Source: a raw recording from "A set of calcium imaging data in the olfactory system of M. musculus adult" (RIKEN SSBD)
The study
In vivo two-photon calcium imaging of sensory neurons, their axon terminals in olfactory bulb glomeruli, and mitral/tufted cells, comparing activity during nasal airflow and during odors at several dilutions.

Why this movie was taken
It is one trial of a concentration series (octylamine, 'Pna' and blank trials) in a living, tracheotomized adult mouse. The odor is 'Pna' (probably phenethylamine) at 1:2700, read from the file label. GCaMP3 (brighter when calcium rises) is in mitral/tufted cells; that these are their dendrites in glomeruli is inferred. Artificial sniffing, one cycle per 0.6 s (inferred). Stimulus times are not recorded; odor onset at about 55 s is inferred from other trials of the series. Both panels show the same 509 x 24 µm strip. Top: fluorescence (gray, lightly smoothed). Bottom: dF/F against the mean of 48-53 s, 4 µm blur: black no change, red +30%, yellow +80%, white +150% or more, blue -25%, cyan -50%. 207 frames, 0.106 s apart, each the mean of 3 scans, from 48.0 to 69.8 s of a 73 s recording. No motion or bleaching correction, and detector offset not subtracted, so drift can mimic change.

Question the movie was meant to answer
Does mitral/tufted fluorescence change around the inferred odor time at this dilution, where along the strip, in which direction, and does it follow the sniff cycle?

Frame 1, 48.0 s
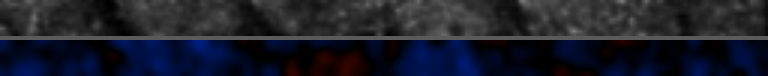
Mitral and tufted cells are the olfactory bulb's output neurons, and this strip probably crosses several glomeruli, where their apical dendrites branch into tufts. Patches of fine, grainy GCaMP3 fluorescence look like dense dendritic neuropil; the oblique dim gaps between them are probably glomerular borders with unlabelled juxtaglomerular cell bodies, or blood vessels. In each glomerulus, sensory axons expressing one receptor type release glutamate onto the tufts, while local interneurons inhibit the tufts and the axon terminals. GCaMP3 reports the resulting calcium, so excitation should brighten a tuft, and a loss of ongoing activity can dim it.

Because the mouse breathes through a tracheal tube, nasal airflow is set by the experimenter. Airflow alone can drive sensory neurons, partly through their mechanosensitivity as known from other work, so the tufts may already be active before odor. The trial asks whether dilute 'Pna' adds to, suppresses or retimes that activity.

About 7 s before the inferred onset, the tufts are near their baseline. Several patches sit modestly below their 48-53 s mean and one slightly above it, which could be different moments of sniff-driven activity, slow drift or noise; one frame cannot show which.

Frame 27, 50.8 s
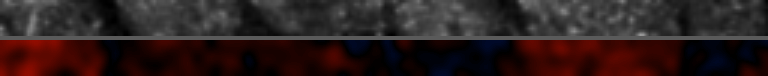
Before the inferred odor time, the mitral and tufted cells are already being driven rhythmically, in every glomerulus along the strip. GCaMP3 peaks in the second tuft at about 48.3, 48.9, 49.5, 50.1 and 50.7 s, with troughs between, so calcium completes a cycle about every 0.6 s, the inferred length of an artificial sniff. The swing is unequal: roughly 15-17% of baseline from trough to peak in the second tuft and the one between the central gaps, but only 7-10% in the leftmost, the third, the wide one right of centre and the far right end.

Airflow probably causes this. In other work, patterned airflow alone excited sensory axons in about half of glomeruli, by differing amounts [PMC13116878], which fits a receptor-specific drive relayed to each tuft. At 50.8 s the leftmost and wide tufts are about 8-10% above baseline while the central one has already returned to it, chiefly because the leftmost peaks slightly later in the cycle. Slow drift cannot produce so regular a rhythm. Sniff-linked focus shifts could add a little, but would not easily give each glomerulus its own size and timing.

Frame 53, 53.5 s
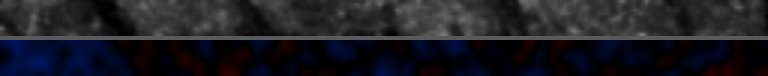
The sniff-paced drive continues unchanged, and every glomerulus still cycles about once per 0.6 s with no sustained change. GCaMP3 in the second tuft peaks about 8-12% above baseline at 51.3, 51.8, 52.4 and 53.1 s and falls 7-9% below it between, and the central tuft keeps step with it. The third, wide and far right tufts share the rhythm at about half that size. By 53.5 s most are near baseline on the way up from a trough.

The leftmost tuft differs mildly: on average its calcium lags the second tuft by about 0.05 s, and its mean sags 3-4% below baseline around 52.3-53.4 s before recovering. A different sniff phase fits the lag, because sensory axons of each receptor type can respond at their own latency within a breath; local inhibition could also shape it. The sag is small enough to be slow drift.

These sniff cycles set the test for the odor: a 'Pna' response must exceed about 10% or outlast a single 0.6 s cycle.

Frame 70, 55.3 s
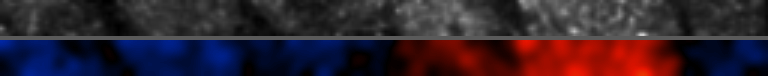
The mitral and tufted cells of the wide tuft right of centre have probably begun responding to 'Pna'. Their GCaMP3 signal is slightly below baseline at 55.2 s, in a sniff trough, and averages about 20-25% above it by 55.3 s, across the whole tuft and stopping at its dim borders. This is well beyond its earlier sniff peaks of 2-8% and starts on the first upstroke after the inferred onset. Its neighbour between the central gaps rises more weakly, from about 7% below to 9% above baseline.

Sensory axons whose receptor binds this odor probably release glutamate onto these tufts, and the resulting depolarization admits calcium. The neighbour's small rise is less certainly due to the odor, because in the blank trial of this series that tuft also brightens near this time.

The three tufts to the left and the far right end sit 4-8% below baseline, just leaving the same sniff trough. The second tuft's low, about 14% at 55.2 s, is somewhat deeper than usual, but the timing fits the ordinary rhythm, so lateral inhibition is not needed to explain it. Whether this is one strong sniff or a sustained response is not yet clear.

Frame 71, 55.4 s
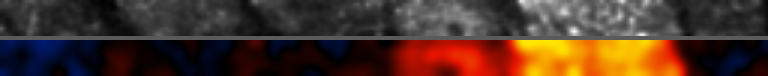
The 'Pna' response is growing steeply in the wide glomerulus, and its neighbour is rising with it. In about 0.1 s the wide tuft climbs from about 22% to 62% above baseline, reaching 56-69% through its interior, while the tuft between the central gaps goes from about 9% to 25%. Because GCaMP3 itself takes time to brighten, so fast a climb suggests that many mitral and tufted dendrites are depolarizing nearly together, probably driven by a synchronous volley from sensory axons and spread within each glomerulus by spillover and gap junctions. A small area within the central tuft that rises less coincides with a dim spot, perhaps an unlabelled cell body or vessel.

The second and third tufts return to about baseline and the leftmost is still about 4% below it, as expected partway up a sniff. One sniff or a sustained response remains undecided.

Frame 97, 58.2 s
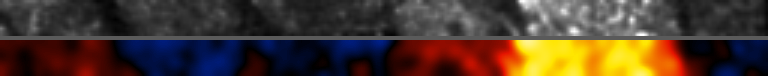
The wide tuft's mitral and tufted cells sustain their response for nearly 3 s, and within it each sniff drives a distinct calcium rise. GCaMP3 reaches about 134% above baseline at 56.0 s and 133% at 56.6-56.7 s, then successive peaks fall to about 122% and 115%, with troughs 30-40% lower every 0.6 s. Repeated receptor input evidently renews the activity faster than the slow sensor can hide. The decline starts after only two full peaks and probably reflects adapting sensory axons or growing inhibition. The level near 78% at 58.2 s is a sniff trough.

The central tuft swings steadily between about 15% and 42%, in step with the wide one. Its blank-trial response reaches almost the same peak, so 'Pna' may contribute little here; residual odor or a flow change when the valve opens could drive it. The leftmost tuft rises gradually, its peaks reaching 18-19% and now lagging its neighbours by about 0.1 s.

The third tuft and far right end lose part of their sniff rhythm: the third's swings shrink from about 9% to 6%, and its peaks from about 4% to near baseline. In the blank trial both tufts rise instead, so 'Pna' probably suppresses their airflow-driven input weakly.

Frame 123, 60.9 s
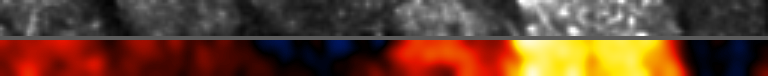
The wide tuft's mitral and tufted cells are still held active by the odor drive more than 5 s after the response began, sniff by sniff and with slowly shrinking peaks. GCaMP3 peaks at about 110% above baseline at 58.5 s, 107% at 59.1 s, then 98%, 97% and about 91% at 60.9 s, while the troughs between sink from about 71% to 60%. So steady a decline fits adaptation of sensory axons or accumulating inhibition; bleaching or drift is unlikely, since the second and leftmost tufts do not fall with it.

The central tuft keeps the same 0.6 s rhythm, its peaks easing from about 42% to 32%. The second tuft cycles between about -4% and 18%, its mean now roughly 6-8% above baseline. The leftmost cycles between about 4% and 21% and peaks about 0.12 s after the second, a longer lag than the 0.05 s before odor. Its input probably arrives later in the breath or lasts longer when odor is present.

The third tuft and far right end keep their reduced sniff swings close to baseline, so their weak suppression persists as long as the odor drive does.

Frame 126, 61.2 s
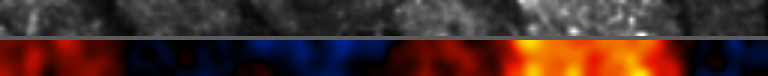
Calcium is falling together in most of the mitral and tufted tufts, as expected while excitatory drive lapses between two sniffs. From 60.9 to 61.2 s the central tuft drops from about 32% to 22% and then 11% above baseline, and the second from 11% to slightly below baseline. The wide tuft sinks from about 91% to 78%, 62% and 50%, while the leftmost peaks one frame later, at 23%, and declines only to 14%, keeping its usual lag.

The fall lasts about 0.3 s, half of the 0.6 s sniff, like every cycle before it, so airflow modulation explains it without the odor ending. However, the wide tuft's 50% is about 10% below its previous trough, so its drive continues to weaken. The central drop is quick for GCaMP3 decay; a slight focus change may contribute.

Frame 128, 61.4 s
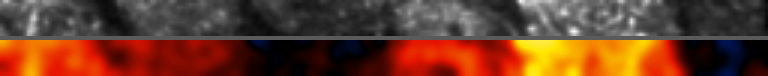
Excitatory drive returns to the mitral and tufted tufts with the next sniff, but the odor-driven glomerulus answers weakly while the leftmost bursts. From the 61.2 s trough, GCaMP3 climbs in about 0.2 s from 11% to 31% above baseline in the central tuft and from -1% to 17% in the second, ordinary upstrokes. The wide tuft gains only about 13%, from 50% to 63%, where earlier sniffs added 25-35%, so its odor drive is probably beginning to fail.

The leftmost tuft instead jumps from 14% to about 41%, nearly twice its highest earlier sniff peak, and is still rising. This is too large for its airflow response, which swung by only 9% before odor. Comparable bursts occur at this time in the other 'Pna' trials and with octylamine, but the blank trial shows only about 10%, slightly later. It may be an odor-off response: the falling concentration could release these cells from inhibition or restore sensory axons silenced by the odor. The third tuft recovers only to near baseline.

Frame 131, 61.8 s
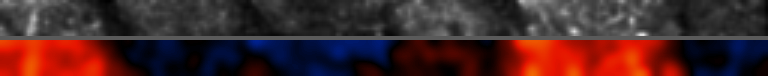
Excitatory drive to most mitral and tufted tufts lapses again, completing a rise and fall in about 0.6 s, while the odor-driven glomerulus loses ground. From 61.4 to 61.8 s, GCaMP3 sinks from about 63% to 29% above baseline in the wide tuft, from 31% to 5% in the central tuft, and from 17% to slightly below baseline in the second. The wide tuft's peak on this sniff was about 63%, against 91% on the one before, and its level is now the lowest since the response took off. Its odor drive is therefore fading, far faster than the gradual decline of earlier sniffs. Odor withdrawal would explain this better than adaptation or accumulated inhibition alone.

The leftmost tuft peaks at about 48% at 61.5 s, one frame after the others, then falls to about 29%. Its burst coincides with the wide tuft's collapse, which fits a response to the odor ending, although a change in airflow could evoke it too. The third tuft and far right end dip 3-5% below baseline, no more than in an ordinary sniff trough.

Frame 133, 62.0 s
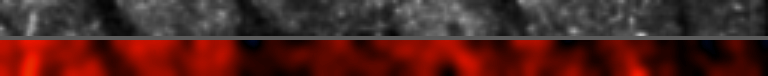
The odor-driven glomerulus has now parted from its neighbours: its mitral and tufted cells keep losing calcium while a new sniff excites the others. Between 61.8 and 62.0 s, GCaMP3 in the wide tuft falls from about 29% to 11% above baseline. Meanwhile the second tuft rises from slightly below baseline to about 19%, the central tuft from 5% to 17%, and the far right end from -3% to about 5%. The third tuft climbs from 5% below baseline to 9% above it, higher than any of its earlier peaks. Its cells had been held near or below baseline during the odor, so this looks like a rebound as a weak suppression lifts.

The neighbours' upturn comes about 0.6 s after the last one, as sniff-locked airflow predicts. With airflow continuing, the wide tuft's missed rise suggests that it has lost odor drive, about 6.7 s after its response began. Odor withdrawal is the simplest guess; accumulated inhibition remains possible. These opposite changes make a uniform focus shift a poor explanation, although the fall is quick for GCaMP3 decay.

The leftmost tuft declines from its burst to about 21%.

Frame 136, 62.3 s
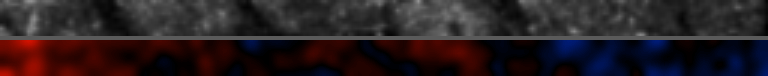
The mitral and tufted cells of the odor-driven glomerulus lose the rest of their response, while their neighbours finish another brief activation. GCaMP3 in the wide tuft falls without a pause, from about 11% above baseline to baseline at 62.2 s and about 3% below it by 62.3 s. The second and central tufts peak near 20% at 62.1 s, then drop to about 3% and 5%. The third tuft peaks near 10% in the same sniff and falls to 2%.

Those peaks come about 0.6 s after the last ones, so airflow continues while odor drive has gone. A later sniff phase now looks unlikely for the wide tuft. A dip of 3% is still within a sniff trough, so whether the cells will undershoot is open; the far right end is equally low.

The leftmost tuft only plateaus near 22% and slides to about 11%, without a clear delayed peak of its own. Its burst is decaying, which could hide the small airflow-driven rise.

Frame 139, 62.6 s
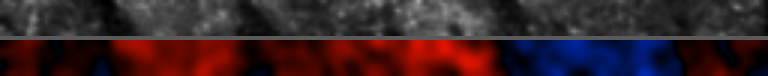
Airflow-driven excitation returns to most glomeruli, while the mitral and tufted cells of the formerly odor-driven one sink below baseline. From a shared low at 62.4 s, about 0.6 s after the previous trough, GCaMP3 climbs by 62.6 s from about -1% to 15% in the second tuft and from baseline to 19% in the central tuft. The third tuft again reaches about 9%, still above its pre-odor sniff peaks, so its rebound lasts more than one sniff. The far right end recovers to about 4%.

The wide tuft instead moves from 3% to about 9% below baseline across its width, out to its dim borders. Its neighbours on both sides rise meanwhile, so a sniff trough or focus shift cannot readily explain this undershoot. It probably loses some of its ongoing activity through adapted sensory axons, lingering local inhibition or after-hyperpolarization; calcium alone cannot separate these.

The leftmost tuft drops to about 4% and shows no upturn by this frame, as its burst fades and its peaks lag.

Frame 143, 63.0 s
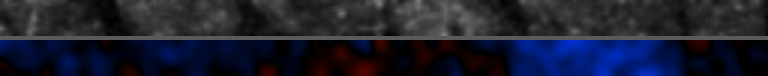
The mitral and tufted cells finish another brief excitation, while those of the formerly odor-driven glomerulus sink deeper into suppression. From 62.6 to 63.0 s, GCaMP3 falls from about 15% above baseline to 4% below it in the second tuft, from about 19% to 1% in the central tuft, and from 9% to about baseline in the third. The low comes roughly 0.6 s after the last trough, so airflow still paces them. The leftmost tuft gains no more than about 1% at 62.7 s, within noise, then slips 4% below baseline as the last of its burst decays.

The wide tuft shows no rise at all, deepening from about 9% to 13% below baseline. Its decline through both phases of its neighbours' cycle favours a lasting loss of ongoing activity, probably from adapted axons, local inhibition or after-hyperpolarization. Part of the fall may also be GCaMP3 finishing its own decay after the long response.

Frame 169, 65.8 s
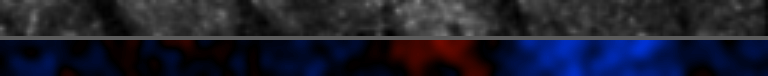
The mitral and tufted cells of the formerly odor-driven glomerulus stay suppressed while their neighbours answer every sniff. GCaMP3 in the wide tuft remains about 11-16% below baseline and swings by only 2-3% per sniff, against about 8% before odor. It has lost both resting calcium and most of its airflow response. More than 3 s of undershoot makes a brief after-hyperpolarization less likely; adapted sensory axons or persistent local inhibition fit better. In other work, suppression of mitral/tufted calcium was nearly always matched by reduced glutamate input [PMC8059884], which favours the axons. Drift may add a few percent, since the leftmost and far right tufts also average 3-6% below baseline.

The second tuft peaks at 63.2, 63.9, 64.4, 65.0 and 65.6 s, 5-9% above baseline, so sniff locking continues cycle by cycle. The central tuft peaks with it at about 20%, easing to 15%: its mean was still raised after the odor and is slowly returning. The third tuft's rebound also fades, from peaks of 8% to about 3%. The leftmost keeps a small rhythm around its lowered mean.

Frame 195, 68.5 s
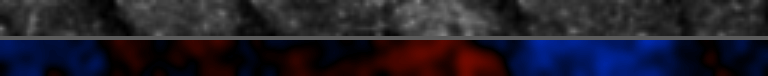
The mitral and tufted cells of the formerly odor-driven glomerulus remain suppressed about 6 s after their undershoot began, while their neighbours still cycle with every sniff. GCaMP3 in the wide tuft stays roughly 11-15% below baseline, even when the central tuft peaks at 14% at 66.2 s and about 8% at 68.5 s. Its sniff swings, about 3-4%, are a little larger than just after the odor but still near half their former size. The mean deficit has eased by only 1-2%, so recovery, if begun, is slow. Such persistence still favours adapted sensory axons or lasting inhibition.

The second tuft cycles between about -12% and 4%, with troughs 0.6 s apart; the low near 67.2 s, about -10%, is one ordinary trough among them. The central tuft's mean sinks from about 5% to 1-3%, completing its return toward baseline. The leftmost and far right tufts average 4-7% and 3-5% below baseline, which may be slow drift, and this could account for part of the wide tuft's deficit.

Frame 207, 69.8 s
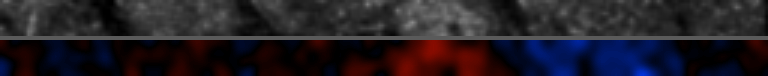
Sniff-paced airflow still drives the mitral and tufted cells 14 s after the inferred odor onset. GCaMP3 in the central tuft falls from about 9% above baseline to 8% below it at 69.0 s, recovers to about 5% at 69.2 s, dips to 7% below at 69.6 s and returns to about 10% at 69.8 s. The second tuft follows between about -12% and 6%. Troughs 0.6 s apart continue the rhythm present since before the odor.

The leftmost tuft peaks at about 4% at 69.3 s and stays raised at 69.4 s, after the second has fallen, so its lag belongs partly to its airflow input.

The formerly odor-driven wide tuft varies between about 14% and 8% below baseline. Its mean deficit, near 15% at its deepest, is now about 12%, and it swings by roughly 4% per sniff instead of 8%. Recovery is thus at most partial more than 7 s after its response ended, so adapted axons or lasting inhibition remain likely, with some drift possible.

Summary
Mitral and tufted cells gather olfactory input in glomerular tufts, where axons from sensory neurons sharing one receptor excite them and interneurons inhibit them. GCaMP3 reports the resulting calcium. Before odor (48-55 s), every tuft cycled about once per 0.6 s, by about 7-17% from trough to peak, probably driven by airflow. At 55.3 s the wide tuft brightened throughout its width, reaching about 62% above baseline at 55.4 s and 134% at 56.0 s. It kept pulsing with each sniff while its peaks shrank to about 91% at 60.9 s, then collapsed to baseline by 62.2 s, probably because odor was withdrawn. The central tuft pulsed between about 15% and 42%, the leftmost climbed slowly and burst to 48% at 61.5 s, and the third and far right tufts lost part of their sniff swings. Afterward the wide tuft settled about 11-16% below baseline, recovering only slightly by 69.8 s, while its neighbours kept cycling. 'Pna' thus probably drove one glomerulus strongly, left it less active, and weakly suppressed others.

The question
Yes, fluorescence changed near the inferred odor time. The wide tuft right of centre rose strongly (55.3-61.8 s), then fell below baseline (62.4-69.8 s). In the blank trial it rose only to about 35%, starting near 56.2 s, so most of this response is probably due to 'Pna'. The central tuft's rise is not specific: the blank evoked nearly the same peak (about 39%), perhaps through residual odor or a flow change. The leftmost rose gradually and the second only slightly. The third and far right tufts decreased: their sniff swings fell by a third to a half, whereas both rose in the blank. All tufts follow a 0.6 s rhythm before, during and after odor, matching the inferred sniff; it is nearly lost in the wide tuft afterward. Sniff and odor times were not recorded, and focus shifts cannot be fully excluded, but lateral movement was only a fraction of a micrometre.

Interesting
1. The most excited glomerulus is the one later suppressed, with its sniff swings cut from about 8% to 2-4%, while its neighbours still cycle (62.6-69.8 s). This could mean adapted sensory axons or lasting local inhibition; other work found mitral/tufted suppression nearly always matched by reduced glutamate input [PMC8059884]. A similar undershoot follows the 1:300 and 1:8100 trials, and a shallower one the blank. I am confident of its glomerular specificity, unsure of its cause; drift may add a few percent. Imaging axon terminals alongside tufts and recording until recovery would test it.

2. The leftmost tuft's calcium peaks about 0.05 s after the second's before odor and 0.11-0.13 s after it during odor, then bursts at 61.3-61.7 s as the wide tuft's drive fails. Bursts at that time recur in the other 'Pna' trials and with octylamine. This may be later input plus an odor-off response. Confidence is moderate for the timing, low for the cause; recording valve and airflow signals would test it.

3. The third tuft's sniff peaks fall from about 4% to near baseline during odor, then rebound to 9-10% (62.0-62.7 s). At 1:300 it is suppressed more, about 7% below baseline. 'Pna' may therefore silence its airflow-driven input, by acting on the sensory neurons or through lateral inhibition. Confidence is moderate; repeated trials with imaged sensory axons would separate these.

